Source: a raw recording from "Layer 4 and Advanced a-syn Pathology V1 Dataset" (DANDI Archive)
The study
Alpha-synuclein preformed fibrils, which seed Lewy-like aggregates, were injected into mouse primary visual cortex (V1). Neuronal calcium was then imaged in vivo, in layer 4 at 3-6 months after injection and, in a different mouse line, at an advanced stage of pathology.

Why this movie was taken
It is one of many runs collected to follow V1 activity after injection. It shows live Scnn1a-Cre:GCaMP8s mouse 1152 at 6 months; the file does not say whether it received fibrils or was a control. GCaMP8s, mainly in layer 4 excitatory neurons, brightens when they fire; it does not label aggregates. The run is labelled DG, read as drifting gratings, but stimulus times are not stored. Left: two-photon fluorescence, fixed contrast. Right: same field, rise above each pixel's 30th percentile in this clip, black 0% to white +78%; fine speckle is noise, embossed edges are tissue motion. The clip covers 0-59.6 s in 150 frames, each averaging 4 raw frames taken at 10 Hz (about 0.4 s per frame), cut from the middle of a 1500-frame run. Frames were rigidly aligned, smoothed and downsized, so brief events are blurred. No bleaching correction is stated. Scale not recorded; orientation may be rotated or mirrored.

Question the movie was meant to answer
Which labelled cells in this field change in calcium signal during a visual stimulation run, when, and how much in common?

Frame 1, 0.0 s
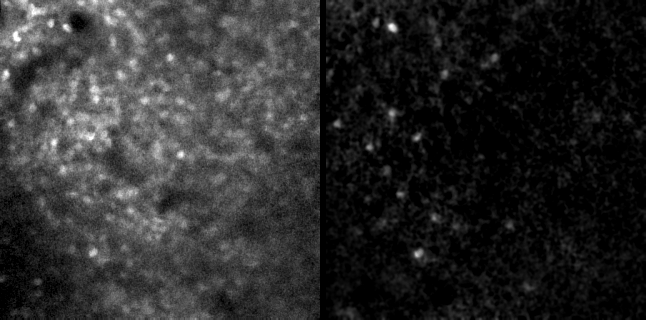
Layer 4 of mouse visual cortex is the main entry point for visual input: small, densely packed excitatory neurons receive thalamic axons, amplify that drive through their local synapses and pass it mostly to layers 2/3. Here many such cells, carrying GCaMP8s, sit in a haze of labelled neuropil, and the dark unlabelled gaps are probably blood vessels. When a neuron spikes, calcium enters through voltage-gated channels, binds the sensor and brightens it, then is pumped out; smoothing over about 0.4 s means each event shows roughly how strongly a cell fired, not its individual spikes. In other V1 recordings, gratings drive cells selectively by orientation and direction, so different subsets should take turns as stimuli change. Synuclein aggregates could alter that responsiveness, but they are unlabelled and this mouse's treatment is unknown.

At this moment activity is sparse. About a dozen compact, soma-sized spots stand above their own baselines, mostly on the more densely labelled side, while most cells and the neuropil stay near rest. Several cells that look bright in raw fluorescence show little rise, so their brightness probably reflects sensor level or resting calcium. The clip starts mid-run, so these cells may be answering a grating or firing spontaneously.

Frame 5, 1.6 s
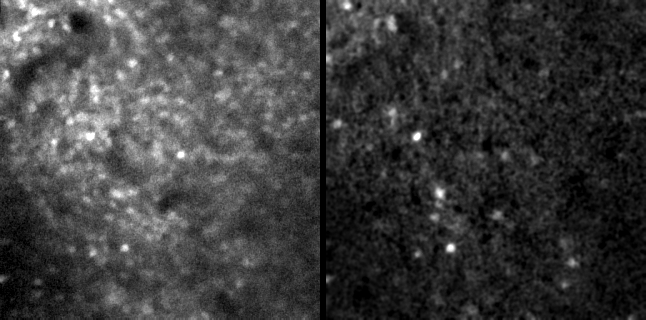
The active set of layer 4 cells is turning over. One cell in the densely labelled region goes from a weak rise to a strong one within about 0.4 s and stays high to 1.6 s. GCaMP8s decays over a few hundred milliseconds in other work, so this plateau probably needs continued spiking rather than one brief burst. Two cells farther along the labelled band join later: one climbs stepwise from about 0.4-0.8 s, the other lights up by 1.2 s. Two of the brightest earlier cells fade, as expected when firing slows and calcium is pumped out. These staggered starts argue against one simultaneous burst.

Beneath them, a weak, diffuse rise spreads over most of the field from about 0.8 s. Labelled dendrites and axons may be sharing a common drive, from a grating or a change in arousal, but a small focus shift or stray light could also lift the whole field.

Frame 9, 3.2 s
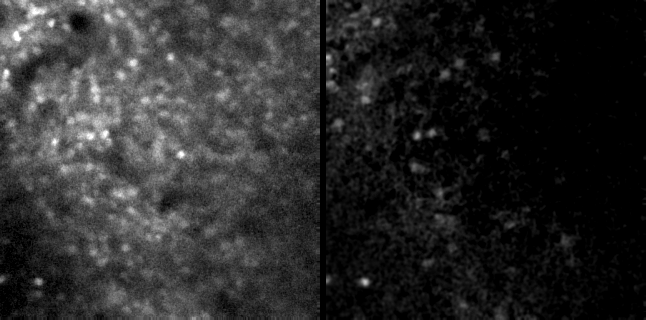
Layer 4 activity passes to a partly new set of cells. The two cells farther along the labelled band that were strong at 1.6 s lose about half of their signal above the surrounding neuropil by 2.4 s, so their firing has probably slowed. A cell in the denser region stays high throughout; its apparent late decline mostly follows the background. Its close neighbour joins abruptly at 2.4 s and begins to weaken by 3.2 s. An isolated cell in the dim margin starts weakly at 2.0 s and is strong at 2.4-2.8 s. Several other cells, including a small group nearer the large dark gap, rise more modestly over 2.0-2.4 s. This clustering could reflect a new grating recruiting differently tuned cells, or spontaneous firing.

The diffuse signal peaks near 2.0 s, then falls, most deeply on the sparsely labelled side. Stray light is unlikely, because the large dark gap brightened far less than the tissue as the signal rose to its peak. Neuropil drive may be subsiding first on that side, but the tissue is also moving slightly, so tilt or focus could contribute.

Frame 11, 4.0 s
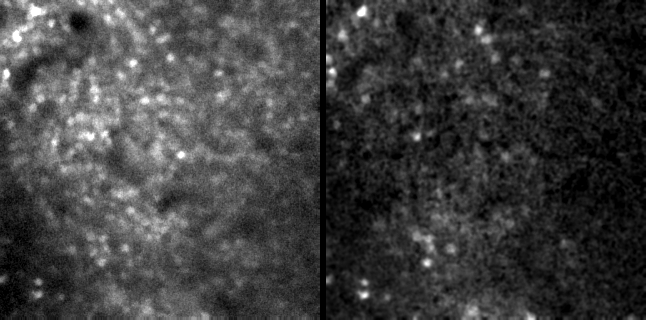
A new subset of layer 4 cells is being recruited, now scattered across the field. A small cluster beyond the dense region and a neighbouring pair on the far side of the labelled band switch on by 3.6 s and stay up at 4.0 s. A cell beside the large dark gap climbs over both steps. They rise well above their surroundings, so the background recovery alone cannot explain them. Their shared onset fits common drive, perhaps a grating, but without stimulus times a spontaneous event is equally possible.

Close neighbours still behave independently. In the dim margin, the cell that was strong at 3.2 s weakens as the one beside it becomes strong at 4.0 s. In the dense region, one of a bright pair fades by 3.6 s while its partner persists, as expected if nearby cells get different inputs.

The diffuse signal also returns, even on the sparsely labelled side. Neuropil drive may be resuming, but so quick a dip and recovery also fits a brief focus shift.

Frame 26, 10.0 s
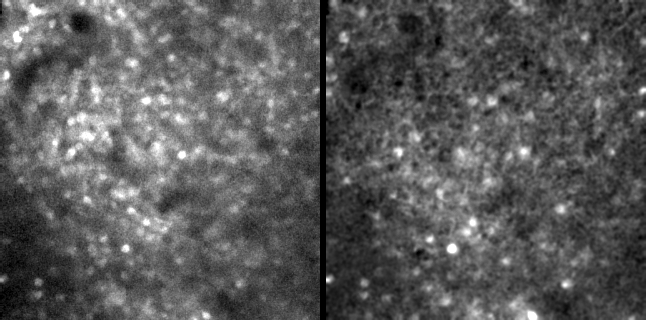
Layer 4 activity moves through successive groups of cells, some of which fire for seconds. In the cluster beyond the dense region, one cell flares by 4.8 s, stays high to 7.2 s and fades gradually while remaining visible to 10.0 s. This far outlasts GCaMP8s decay, so the cell probably keeps spiking. A nearby cell does the reverse: quiet at 4.8-6.0 s, moderate from 8.0 s, strongest at 10.0 s. The pair in the dim margin weakens by 7.2 s, while a group along the labelled band strengthens from 7.2 s, gains members at 8.8 s and dims by 10.0 s. Such handovers fit differently tuned inputs as gratings change, though spontaneous firing remains possible.

The diffuse signal drops sharply at 6.0 s on the sparse side, then surges across the field at 7.2 s, again at 8.8 s and most strongly at 10.0 s, with fine, process-like texture. Running or arousal could drive the neuropil and also move the brain, and the tissue is restless through most of this interval. A focus change may therefore explain part of the brief 10.0 s peak and some cells' apparent switching.

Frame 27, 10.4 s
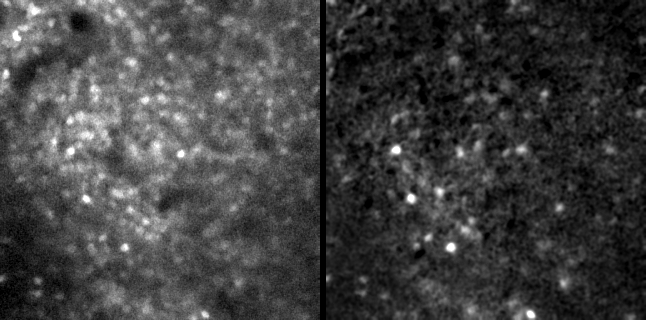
Two layer 4 cells fire strongly just as the shared signal collapses. One, at the edge of the densely labelled region, goes from a moderate to a strong rise. The other, between that region and the labelled band, was already beginning to rise at 10.0 s and more than doubles its signal above the surrounding neuropil, ranking now among the most active cells. Because both brighten while their surroundings dim, a field-wide change cannot explain them; a burst of spikes within this 0.4 s probably does. The strongest cell beyond the dense region stays high, so it is probably still spiking, whereas one of its neighbours in the band fades.

The neuropil rise roughly halves almost everywhere at once, losing its fine, process-like texture, while the tissue shifts slightly. Ending synaptic drive could produce this, since GCaMP8s decays nearly this fast. The 10.0 s peak lasted only one 0.4 s step during movement, however, so motion or focus may have inflated it. Modest dimming of other cells is therefore weak evidence that they stopped firing.

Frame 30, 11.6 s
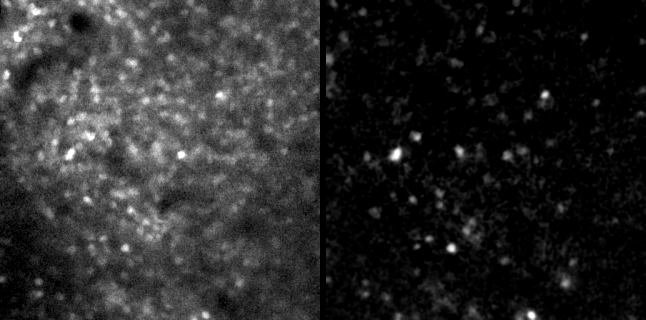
The two layer 4 cells that flared at 10.4 s now diverge. The one between the dense region and the labelled band declines steadily, to a little over half of its peak by 11.6 s. This is slower than GCaMP8s decay alone, so its firing probably tapers rather than ending with one short burst. The one at the edge of the dense region stays strong, so it probably keeps spiking. Its signal elongates at 11.2 s while the cell beyond the dense region stays round, so an adjoining neighbour has probably joined it.

New activity peaks near 11.2 s. A cell just beside that pair starts by 10.8 s, while one nearer the field's centre and an isolated one on the sparsely labelled side strengthen at 11.2 s. These scattered, nearly shared onsets fit common drive to a few similarly tuned cells, though chance overlap is possible.

At 11.6 s the neuropil abruptly falls to near baseline, yet the strongest cells persist. Losing about two thirds of its excess in 0.4 s fits calcium clearance and sensor decay after drive is withdrawn. The dark gap loses far less light than the tissue and the resting cells keep their pattern, so stray light or a focal jump is unlikely to explain most of it.

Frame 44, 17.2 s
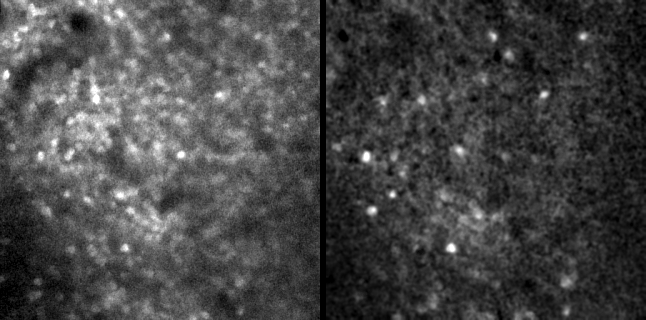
Layer 4 firing passes gradually from the cells that dominated at 11.6 s to a few that stay active for seconds. The leading cell at the edge of the dense region declines slowly against its surroundings, still clear at 14.8 s and weak by 16.4 s; its sharper apparent fall near 12.4 s mostly follows the neuropil. Its neighbour toward the dim margin becomes strong by 13.6 s, alongside the cell nearer the field's centre. Both still stand out at 15.2 s, when the neuropil is near baseline, and at 17.2 s; this outlasts GCaMP8s decay, so repeated spiking probably sustains them.

Between the dense region and the labelled band, two adjacent cells take turns: one peaks at 14.4-14.8 s and fades by 16.4 s, the other peaks at 15.2 s and lasts longer. Such staggering suggests different inputs, despite their proximity.

The neuropil falls below baseline by 12.4 s, returns at 13.6 s, collapses by 15.6 s and is strong at 17.2 s, when several scattered cells also join. The tissue is almost still throughout, and the dark gap brightens far less than the tissue, so movement and leaked light explain these swings poorly; shared synaptic drive is more likely. The cell beyond the dense region more than doubles above its surroundings by 17.2 s, so its renewed firing is probably real.

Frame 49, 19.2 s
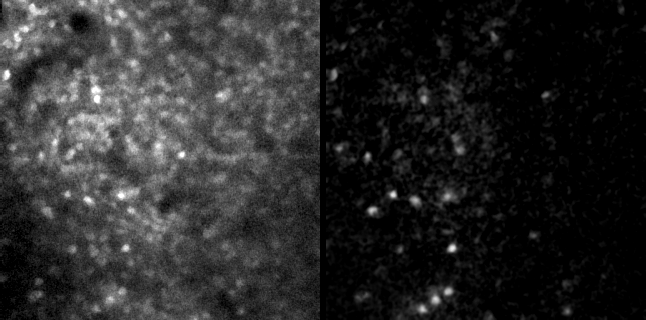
Layer 4 firing is handed to a new local group as several sustained responders wind down. In the sparsely labelled tissue on the far side of the field from the large dark gap, three cells lie in a row. The middle one rises modestly by 18.0 s and is strong by 18.4 s, and its two neighbours catch up by 18.8-19.2 s. They brighten while the background falls, so calcium is probably entering through new spiking; shared input or similar tuning could link them, and so could chance.

Between the dense region and the labelled band, another cell rises from 18.4 s and holds, close to two that stay active throughout. The dense region's edge cell fades steadily from 17.2 s, and the isolated sparse-side cells also weaken.

The neuropil dims first on the sparse side, from about 18.0 s, then drops almost everywhere at 19.2 s. The tissue is nearly still, the resting cells keep their pattern and the dark gap changes little, so waning synaptic drive is the likelier explanation for both phases. The persistent cells barely dim relative to their surroundings at 19.2 s, so they probably keep firing through the drop.

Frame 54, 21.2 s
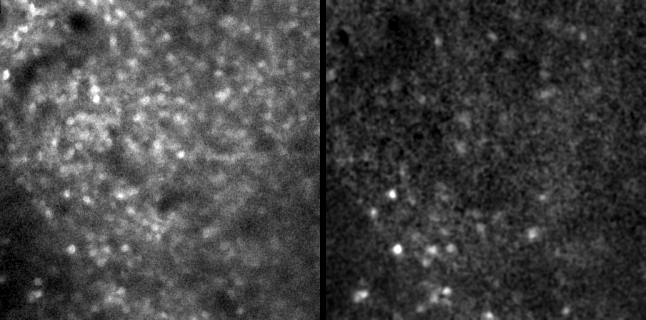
Layer 4 firing passes from the row of three to a new group, which lies between the dense region and that row and in the sparse tissue around it. The three cells dim steadily through 20.4 s, as expected when firing slows and calcium is pumped out, though the one nearest the field's centre partly persists. Several responders below the dense region fade too, but one remains strong to 21.2 s and probably keeps spiking.

The replacements ramp up rather than flash. One cell, faint until 20.4 s, is strong at 20.8 s and among the strongest by 21.2 s. A near neighbour, a cell toward the outer margin and one on the sparse side also rise over 20.4-21.2 s. This near-shared recruitment fits a new grating or spontaneous common drive.

The neuropil recovers gradually, first on the sparse side from 20.0-20.4 s. At 21.2 s the large dark gap stays near baseline while surrounding tissue brightens, which weakens the case for leaked light. Synaptic drive or slow focus drift remains plausible, and raw detail changes at 21.2 s.

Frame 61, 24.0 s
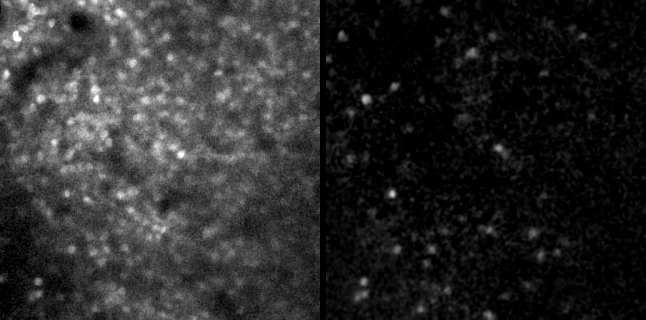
Layer 4 activity moves to a local group between the large dark gap and the densely labelled region. One cell rises faintly by 22.0 s, a neighbour joins by 22.4 s, and by 23.2 s that neighbour is the group's strongest, with a third cell beside it. The tissue shifts slightly at 22.4 s, but the compact, strong signals at 23.2-23.6 s are probably real spiking. A cell nearer the field's centre joins by 23.2 s. This clustered recruitment could reflect shared thalamic or local input, a new grating or chance.

Meanwhile, one strong cell below the dense region fades from 22.0 s, while another stays active throughout and probably keeps spiking. In the dim margin, a second cell rises beside one already active by 23.2 s, so close neighbours again start at different times.

The neuropil dips by 22.0 s, partly recovers by 22.4 s, then collapses field-wide at 24.0 s. Resting cells keep their pattern and the dark gap dims little, so withdrawn drive is likelier than a focal or light change. The new group's leader still stands well above its surroundings, so most of its apparent dimming is the lost neuropil rather than a stop in firing.

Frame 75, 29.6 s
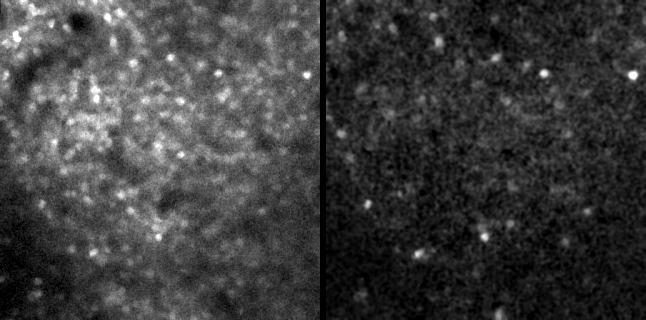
Layer 4 firing passes through a lull and then recruits a new, widely scattered group. Most cells active at 24.0 s wind down by 27.6 s, including the leaders between the large dark gap and the dense region and the one near the field's centre. Their failure to return when the background recovers supports reduced firing rather than focus loss alone. One cell below the dense region, toward the dim margin, is strong by 26.0 s and still stands out at 29.6 s, probably through repeated spiking.

By 28.8 s, a cell on the less densely labelled side, faint at 26.8-27.6 s, becomes strong, while one along the labelled band and another between that band and the dim margin also switch on. A cell at the far field edge starts weakly, then becomes the strongest by 29.6 s. Such distant, near-shared recruitment fits common input to similarly tuned cells, perhaps a new grating, or spontaneous coactivity.

The neuropil rises throughout the field at 28.8-29.6 s, consistent with shared synaptic or arousal drive, though focus may contribute; the strongest cells far exceed it.

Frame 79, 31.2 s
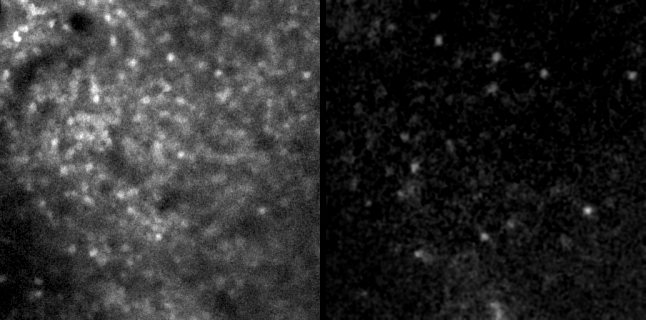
The scattered layer 4 group that switched on at 28.8-29.6 s is winding down, and a few other cells take over. The far-edge cell and its partner on the less densely labelled side dim stepwise through 31.2 s. This is slower than GCaMP8s decay alone, so their firing probably tapers rather than stopping at once. The cell below the dense region, toward the dim margin, also falls to about half of its recent level but keeps a weak signal above its surroundings, so it may still be firing at a low rate.

Replacements start separately. Cells at the dense region's lower edge rise from 30.4-30.8 s, and one remains clear at 31.2 s. Another, on the less densely labelled side, appears by 30.8 s. A sparse-side cell, only moderate until 30.8 s, becomes the strongest at 31.2 s as its surroundings darken, so new spiking is likely.

The neuropil falls from 30.4 s, deepest on the less densely labelled side, while a diffuse patch beyond the labelled band brightens at 31.2 s. Regional drive could differ, but the tissue shifts at 30.8-31.2 s, so opposite changes also fit tilt or focus drift, which may exaggerate the fading.

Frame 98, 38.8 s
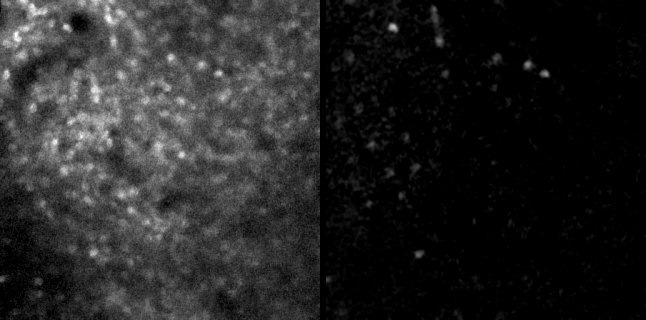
Layer 4 enters its longest lull so far. The sparse-side cell that led at 31.2 s is weak by 32.4 s and nearly gone by 34.4 s, the far-edge cell also fades, and the neuropil stays near or below baseline until about 36.4 s, apart from small rises near 32.8, 34.0 and 35.6 s. Many cells remain distinct in raw fluorescence, so gross defocus is unlikely. A blank screen, an ineffective grating or lower arousal could withdraw drive, though slow focus drift may contribute.

Two adjacent cells on the less densely labelled side escape the lull. One is strong at 32.0-32.4 s; its neighbour joins by 33.6 s and leads at 35.2 s, the first regains strength at 36.0-36.4 s, and both persist to 38.8 s. Repeated spiking, partly shared but separately timed, probably sustains them. A third cell, at the field edge beside the dim margin, is active from 34.8 to 36.4 s.

Activity widens again from 37.6 s: a cell beside the large dark gap switches on, and one beyond the labelled band revives. A thin streak near the gap appears at 37.6 s and stays in place. The tissue is almost still, so an active dendrite is likelier than a motion edge. The brief sparse-side neuropil rise at 37.6 s is gone by 38.8 s.

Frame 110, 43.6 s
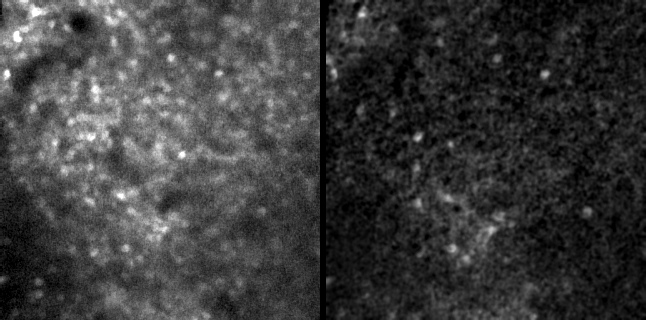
Layer 4 moves from a few persistent responders to a local surge. At 40.4 s the neuropil collapses field-wide, yet the cell beside the large dark gap, the one beyond the labelled band and the adjacent pair stay visible, probably through repeated spiking. The pair again separates: one leads at 41.2 s, its neighbour peaks at 42.0 s, and only that neighbour clearly remains at 43.6 s. A sparse-side cell is active from 40.4 to 42.0 s, and another farther out appears at 42.0 s and lasts.

As the cells beside the gap and beyond the band fade, a cell and a diffuse patch at the dense region's lower edge brighten at 42.8 s. By 43.6 s that patch is gone, and cells and elongated processes along the labelled band brighten instead. Successive local groups could be receiving different inputs, but edge-like signal near the dark gap suggests tissue movement, so part of the elongated signal, like the earlier streak, may be displacement.

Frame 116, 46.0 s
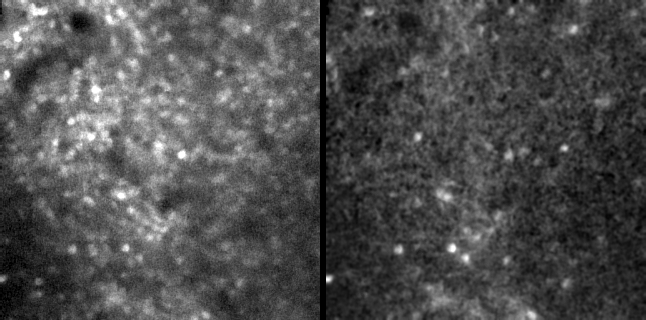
Layer 4 first consolidates its local group, then recruits a wider set of cells. As the neuropil darkens to 44.8 s, the diffuse signal along the labelled band resolves into compact cells, two of them adjacent, and an elongated neighbour persists. This supports real firing there, so my earlier displacement explanation now looks less likely for most of that signal. The two band cells fade from 45.2 s. Just beyond them, a close pair stays active, with the lead passing from one cell to the other by 44.8 s. A dense-region cell also holds throughout, probably by repeated spiking.

On the less densely labelled side, the last of the earlier pair winds down by 44.8-45.2 s. Replacements start separately: a cell near the field's centre from 44.4 s, one in the dim margin from 44.8 s, one at the field edge by 45.2 s, and two sparse-side cells by 45.2-45.6 s. Staggered starts fit differing inputs better than one common trigger.

The neuropil recovers from 45.2 s and rises broadly at 46.0 s, while the large dark gap stays low; returning synaptic or arousal drive is plausible, though focus may contribute.

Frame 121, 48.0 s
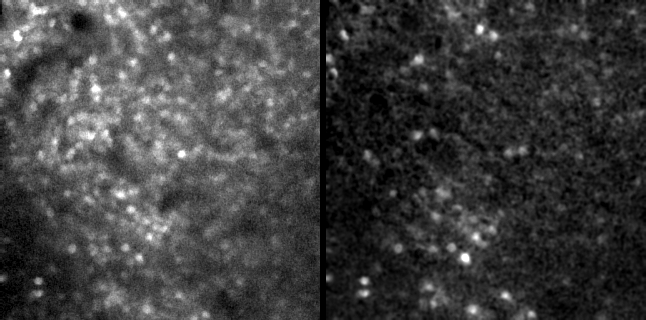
Layer 4 activity becomes more clustered as the surge widens. In the dim margin, two close neighbours rise almost together, faint at 46.8 s and strong by 47.6-48.0 s. This contrasts with the staggered firing usual among neighbours here and suggests shared input or similar tuning. Beyond the labelled band, the close pair switches lead: one cell wanes after 46.4 s while its partner becomes the strongest and holds, probably by repeated spiking. A band cell beside them flares by 46.8 s, then fades over about a second.

In the dense region, three neighbours alternate. The first fades by 46.8 s as the other two appear; one of these peaks at 47.2 s, then the first returns by 47.6 s. Such quick exchange fits separate inputs, although small focus shifts could contribute.

The neuropil first drops on the less densely labelled side at 46.8 s, recovers, then darkens most in the dense region at 48.0 s. Regional drive or tilt could explain this reversal, but active cells still stand out there.

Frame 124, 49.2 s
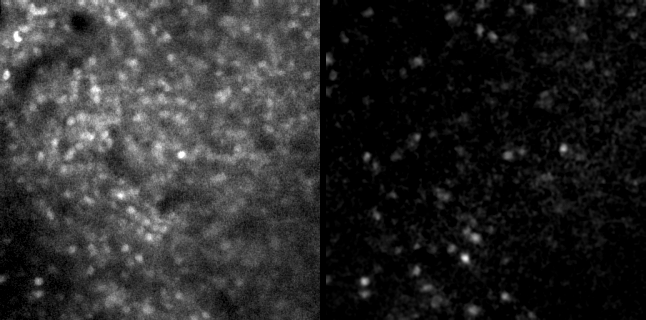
Layer 4 activity narrows again, with a few cells still firing while most of the surge winds down. The leader beyond the labelled band stays strong throughout; it has now been active for over four seconds and is probably still spiking. The dim-margin pair, which rose together, separates: one cell stays strong while its partner weakens by 48.8 s. Shared input may have started both, but it did not sustain them equally. In the dense region, one of two neighbours is nearly gone by 48.4 s and the other fades more slowly.

Two cells move against this trend. One on the less densely labelled side switches on by 48.4 s, and another, between the band and the dim margin, is clear by 48.8 s. Both hold as their surroundings darken, which supports new spiking.

The neuropil rises briefly at 48.4 s, then falls in two steps at 48.8 and 49.2 s across the field. The resting cells keep their pattern and the dark gap changes little, so withdrawn drive explains this better than a focus or light change. Dimming at that step alone is still weak evidence of silence, because each cell also loses the surrounding neuropil signal.

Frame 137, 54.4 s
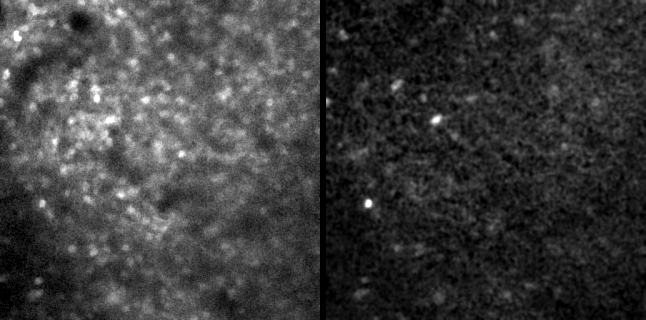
Layer 4 narrows to two dominant cells with long responses. A cell below the dense region, at the dim margin, is strong by 50.8 s and still strong at 54.4 s. A second, at the dense region's edge, climbs steadily from a weak rise at 50.8 s to a strong one by 52.0 s and also holds. Both stand out through the background loss at 51.2-52.0 s and its return, and far outlast GCaMP8s decay, so repeated spiking probably sustains them. Their different onsets argue against a single shared trigger. A cell between the dim margin and the band instead peaks near 50.8 s, falls to about half by 52.0 s and tapers further, fitting a shorter response.

The long-lasting leader beyond the band dwindles to near baseline by 53.6 s, and most surge cells fail to return with the background. Their firing therefore probably did fall, rather than only losing the surrounding neuropil signal at 49.2 s. The dim-margin pair fades later, by 53.6-54.4 s.

By 54.4 s the neuropil has risen broadly while few cells are active. It may carry thalamic or other input that drives few local cells, or activity outside this plane, so here the two are uncoupled.

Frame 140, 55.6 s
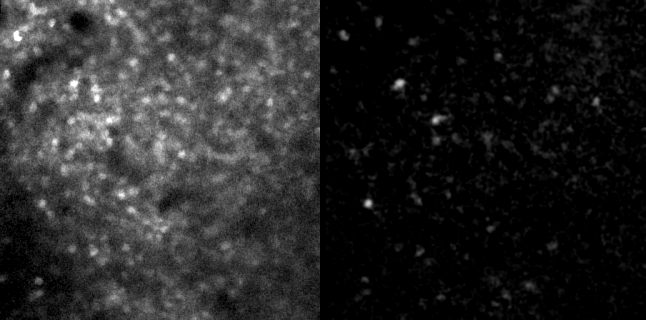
A new leader joins the two dominant layer 4 cells. A cell in the dense region's side toward the large dark gap, only moderate at 54.4-54.8 s, becomes strong by 55.2 s and stays so at 55.6 s. It holds while its surroundings darken and brightens in raw fluorescence too, so new spiking is likely. The dense region's edge cell keeps nearly the same signal above its surroundings from 54.4 to 55.6 s. Its apparent weakening therefore follows the neuropil, and it is probably still firing. Its signal stretches to one side at 55.6 s, where a neighbour may be joining, though displacement could mimic this. The cell below the dense region does lose about a third of its rise but remains strong.

Weaker responders appear separately: one on the less densely labelled side from 54.8 s, another beside the large dark gap at 55.2 s.

The neuropil declines over 54.8-55.6 s rather than in one jump, and the dark gap dims far less than the tissue. Withdrawn synaptic drive followed by calcium clearance explains this better than stray light; a small focal change cannot be excluded. The new leader strengthens against this decline, so its input is partly separate from the shared drive.

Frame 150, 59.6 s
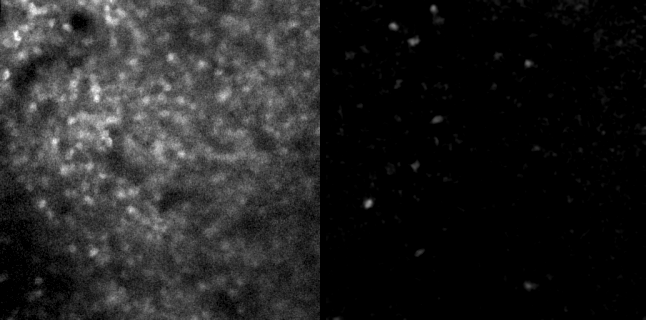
Layer 4 activity moves toward the large dark gap as the dense region quiets. Three nearby cells join in turn: one beside the gap strengthens by 56.8 s, another at the field edge flares by 57.6 s, and a third appears by 58.4 s. All remain visible at 59.6 s despite a field-wide background collapse at 59.2 s, so spiking is likely; the staggered onsets suggest partly separate inputs.

The recent leader on the dense region's gap side fades between 57.6 and 58.4 s. The dense region's edge cell holds steadily until about 58.0 s and then weakens. The cell below the dense region has stood out since about 50.8 s, probably through repeated spiking. On the less densely labelled side, one of the pair that stayed active through the earlier lull returns from 56.0 s. A cell beyond the band and another sparse-side cell become clear by 58.4 s.

Across the clip, small, changing subsets fire for seconds, with only occasional shared onsets, while the neuropil swells roughly every four seconds. That rhythm suggests a repeating visual drive, but which cells each grating recruits, and whether synuclein alters them, cannot be read here.

